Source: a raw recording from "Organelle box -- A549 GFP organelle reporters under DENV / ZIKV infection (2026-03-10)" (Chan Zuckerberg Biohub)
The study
Live A549 human lung adenocarcinoma cells, each well carrying one GFP-tagged organelle marker, were imaged in 3D every 6 hours on a spinning-disk confocal in two uninfected wells, one Dengue-infected well and one Zika-infected well. For this marker the archive holds 32 uninfected, 8 Dengue and 16 Zika fields.

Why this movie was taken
It is one field of an uninfected control well (B1), part of a systematic collection and not chosen for what it shows; it may be uneventful. Two grey panels show the same field. Left: GFP-tagged NPM1, a nucleolus marker, as the archive's maximum projection, which may not span the cells' whole depth; it is reduced in size, shown with gamma 0.7 and fixed contrast, and the brightest parts can saturate. Right: label-free phase reconstructed from brightfield, one plane. 0.353 µm per pixel. Only 4 frames, at 0, 6, 12 and 18 h after the first frame, so cells can move, divide or detach unseen between frames. No correction for bleaching, drift or focus was added. Fields of one well may overlap and are not independent replicates.

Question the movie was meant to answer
What do the NPM1 signal and the cells' appearance and number look like over 18 h without virus, as a baseline for the infected wells?

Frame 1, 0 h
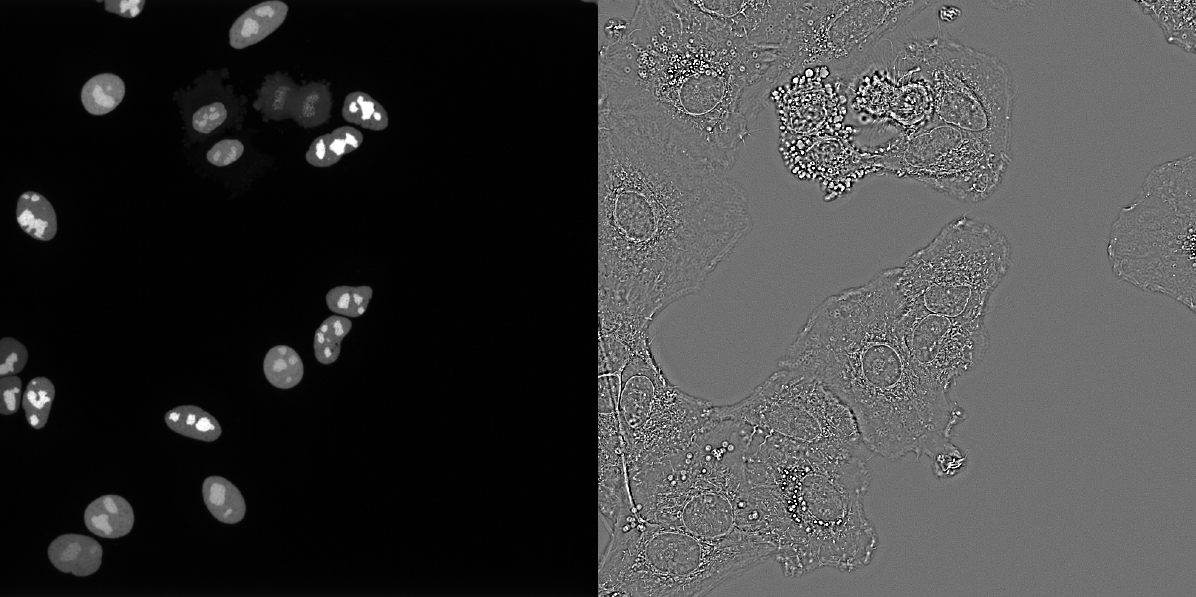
These A549 lung cancer cells carry GFP on NPM1, a chaperone that, as known from other work, shuttles between nucleolus and nucleoplasm and helps form the nucleolus's outer granular component, where ribosomal subunits are assembled. Nucleolar shape therefore reflects ribosome production and stress. This uninfected field asks how much NPM1 and cell number vary without virus, the baseline against which Dengue or Zika effects can be judged.

The cells are spread in islands with open space between them, so they have room to grow. Most of the roughly 20 nuclei are in interphase, concentrating NPM1 in one to several irregular nucleoli over a nucleoplasmic pool. They form two groups: in some, nucleoli are only about twice as bright as the nucleoplasm, in others about three to six times. The weak-contrast nuclei usually have the brighter nucleoplasm, so these cells differ in how NPM1 is partitioned, not simply in how much tag they make.

One cell is dividing: two separated chromosome sets face each other across a furrowing cell, in late anaphase or early telophase. Its nucleoli have dispersed, leaving NPM1 through the cytoplasm and along the chromosomes, consistent with the known perichromosomal layer (PMC4032110). Beside it, two small nuclei already hold several nucleoli, yet their blebbed cytoplasm retains faint NPM1. They are probably new daughters still importing it, although stressed or dying cells could look similar.

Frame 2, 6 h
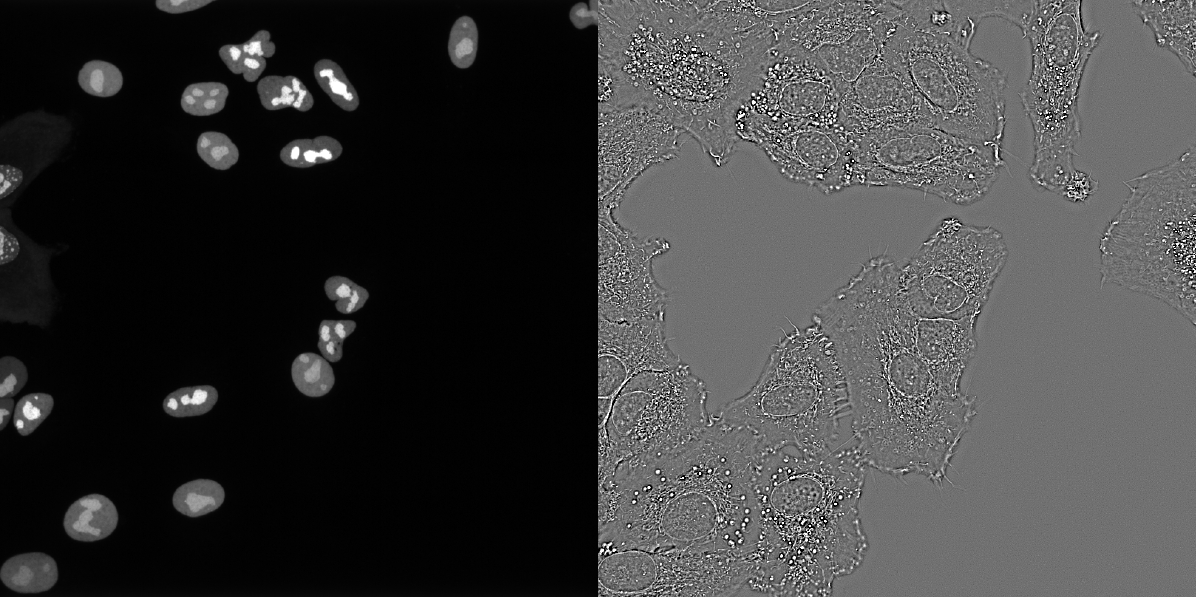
The cells are completing division and rebuilding nucleoli, as expected of a growing culture. The two small nuclei in blebbed cells are now larger, with distinct nucleoli and almost no cytoplasmic NPM1, and their cells have flattened into the island. That recovery supports the new-daughter reading over dying cells: NPM1 was probably reimported as the nuclei grew and the cells respread.

The anaphase/telophase cell is gone. Two lobed nuclei with bright, clustered nucleoli nearby are probably its daughters, showing how fully NPM1 can reassemble within 6 h, although the gap prevents certain tracking.

At the side of the field, a bright interphase nucleus has been replaced by two nuclei with many small NPM1 spots and faint cytoplasmic signal. They are probably its daughters, caught at an earlier stage when small nucleolar bodies have yet to merge.

Elsewhere, interphase nuclei keep compact nucleoli over a nucleoplasmic pool. Visible nuclei number about 22, but cells also enter the field, so this is not pure proliferation.

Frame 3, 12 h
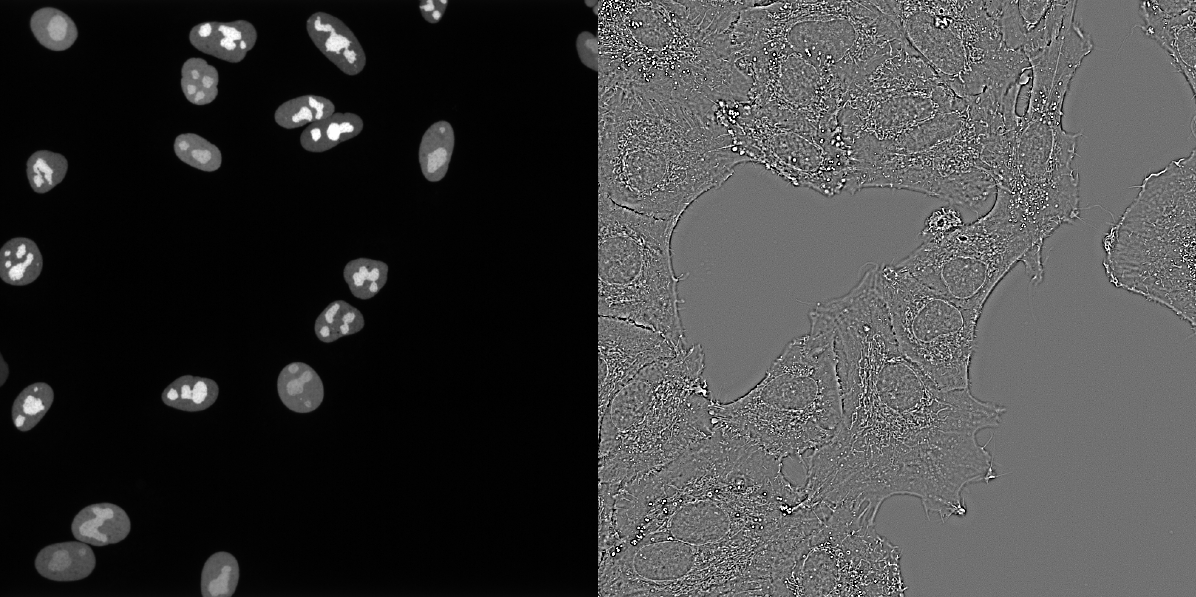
The daughter cells at the field's side have largely rebuilt their nucleoli. Their many small NPM1 spots have been replaced by branched nucleoli, with a few smaller round bodies left in one daughter, and cytoplasmic NPM1 has fallen to the level of neighbouring interphase cells. This supports the earlier reading of new daughters: the small bodies probably fused around active ribosomal genes while leftover NPM1 was imported.

Several lobed nuclei elsewhere have become rounder or more oval, perhaps through post-mitotic growth or cell spreading. Established interphase nuclei change little: one retains four nucleoli and a neighbour two. Each followed nucleus also keeps its contrast between nucleolus and nucleoplasm, low or high, and the anaphase cell's probable daughters match each other at about fourfold. Stable partitioning shared by sisters suggests an inherited cell property rather than momentary stress. Two nuclei have widened markedly, the central weak-contrast one to about 235 µm² and one in the upper island to about 270 µm², as expected of cells nearing division, although flattening could do the same.

The cells have also spread and migrated. The cell that entered from the field's edge by 6 h has carried its nucleus about 40 µm further in, helping close the gap so that the upper and central islands touch. They partly enclose an open space whose smooth, concave margins suggest contractile tension. No mitotic figure is visible, and about 21 nuclei remain in view, so the count is flat despite completed divisions, with cells also crossing the field edge.

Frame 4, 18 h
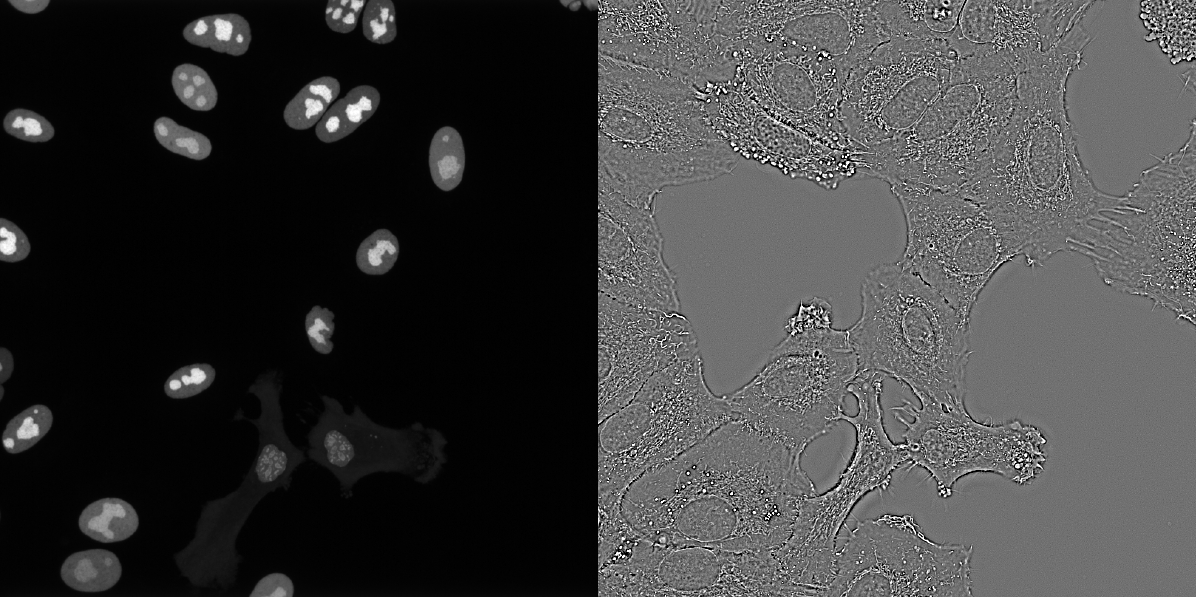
One cell, and probably a second, has divided between frames. The large, weak-contrast nucleus in the central island is gone. Nearby are two small nuclei of about 90 to 100 µm², packed with fine NPM1 spots, each in a narrow, still-spreading cell with cytoplasmic NPM1, one with a blebbed edge. The parent's large size fits a G2 cell. As in the earlier daughters, the spots are probably prenucleolar material awaiting fusion while import continues, which suggests a division within the last few hours; their dimness reflects that unfinished import.

In the upper island, the nucleus that had widened to about 270 µm² is also gone. Two smaller nuclei lie side by side at the field's edge, with its strong nucleolar contrast and several separate nucleoli. They are probably its daughters at a later stage, with import complete, although one could have moved in from outside.

Most older nuclei keep their nucleolar number. The side pair's nucleoli have become more compact, consistent with the hours-long coalescence known in human cells (PMC6879204). One nucleus beside the new daughters has lost about a third of its outline, becoming narrow and notched, perhaps from cytoskeletal forces, although early damage is possible; its merged nucleoli may simply overlap.

The isolated cell now meets the cell that migrated in, through finger-like extensions. At the corner, a rounded, heavily blebbed cell with lobed nuclear pieces lacks the cytoplasmic NPM1 of new daughters, so it may be dying. About 23 nuclei are visible, but those wholly inside the field number about 15, as before, so division brings no clear net gain.

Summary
NPM1 shuttles between nucleolus and nucleoplasm and, as known from other work, helps form the nucleolar layer where ribosomal subunits are assembled. Nucleoli disperse when a cell divides and must be rebuilt in each daughter.

At 0 h most A549 nuclei held compact nucleoli. One cell was in late anaphase or early telophase, with NPM1 in its cytoplasm and along its chromosomes, and beside it were two probable new daughters. By 6 h these had flattened and rebuilt nucleoli, while a new pair at the field's side held fine NPM1 spots. By 12 h that pair had branched nucleoli, and no dividing cell was visible. By 18 h a large central nucleus had probably divided, giving two narrow, spreading cells with spotted nuclei and cytoplasmic NPM1. A large nucleus in the upper island had probably divided too, leaving a pair with rebuilt nucleoli.

Spots probably become nucleoli by fusion and import, although neither was seen directly. Meanwhile cells spread and a migrating cell helped join the islands, then met an isolated cell by 18 h. Open ground fell from roughly 45% to 32% of the field.

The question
Without virus, interphase NPM1 stays nuclear and brightest in nucleoli, but nuclei fall into two groups: nucleoli about twice, or about three to six times, as bright as nucleoplasm. Clear cytoplasmic NPM1 appears at 0, 6 and 18 h, only in dividing or probable recently divided cells, and is absent at 12 h. Cells stay mostly flat and attached, with brief blebbing in probable daughters. One rounded, blebbing cell at the field's corner at 18 h may be dying. Visible nuclei go from about 20 to 22, 21 and 23, but nuclei wholly inside the field stay at about 15 or 16.

The movie answers partly. All four frames show the normal appearance, but one field with 6 h gaps and cells crossing its edge cannot give a growth or death rate. For infected wells, cytoplasmic or spotted NPM1, a bright nucleoplasm, a notched nucleus or a single blebbing cell would not alone indicate infection.

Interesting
1. Two probable sisters from 0 h settle at different nucleolar numbers, four and two, and keep them from 6 to 18 h. Modelling suggests that the chromatin network hinders fusion (PMC8613291), so coalescence is not inevitable. Confidence is moderate, because projection can merge nucleoli. Test with 3D imaging every few minutes and labelled ribosomal DNA.

2. Two nuclei widened by 12 h, to about 235 and 270 µm², before their probable divisions. Size alone is a poor predictor, since another nucleus reached about 260 µm² without dividing by 18 h, and flattening also enlarges an outline. Confidence is low to moderate. Test with a cell-cycle reporter and nuclear volumes.

3. Each followed interphase nucleus keeps its weak or strong nucleolar contrast for as long as it is followed, and probable sisters match. Both groups also occur in another field of this well and in one of the other uninfected well. Nucleolar stress moves NPM1 into the nucleoplasm in other work (PMC5133708), but a stable, shared state looks more like an inherited one, perhaps a subclone with different tagging. Confidence is moderate for the stability and low for the cause; saturation may understate the strong group. Test by staining endogenous NPM1 and following lineages for several generations.

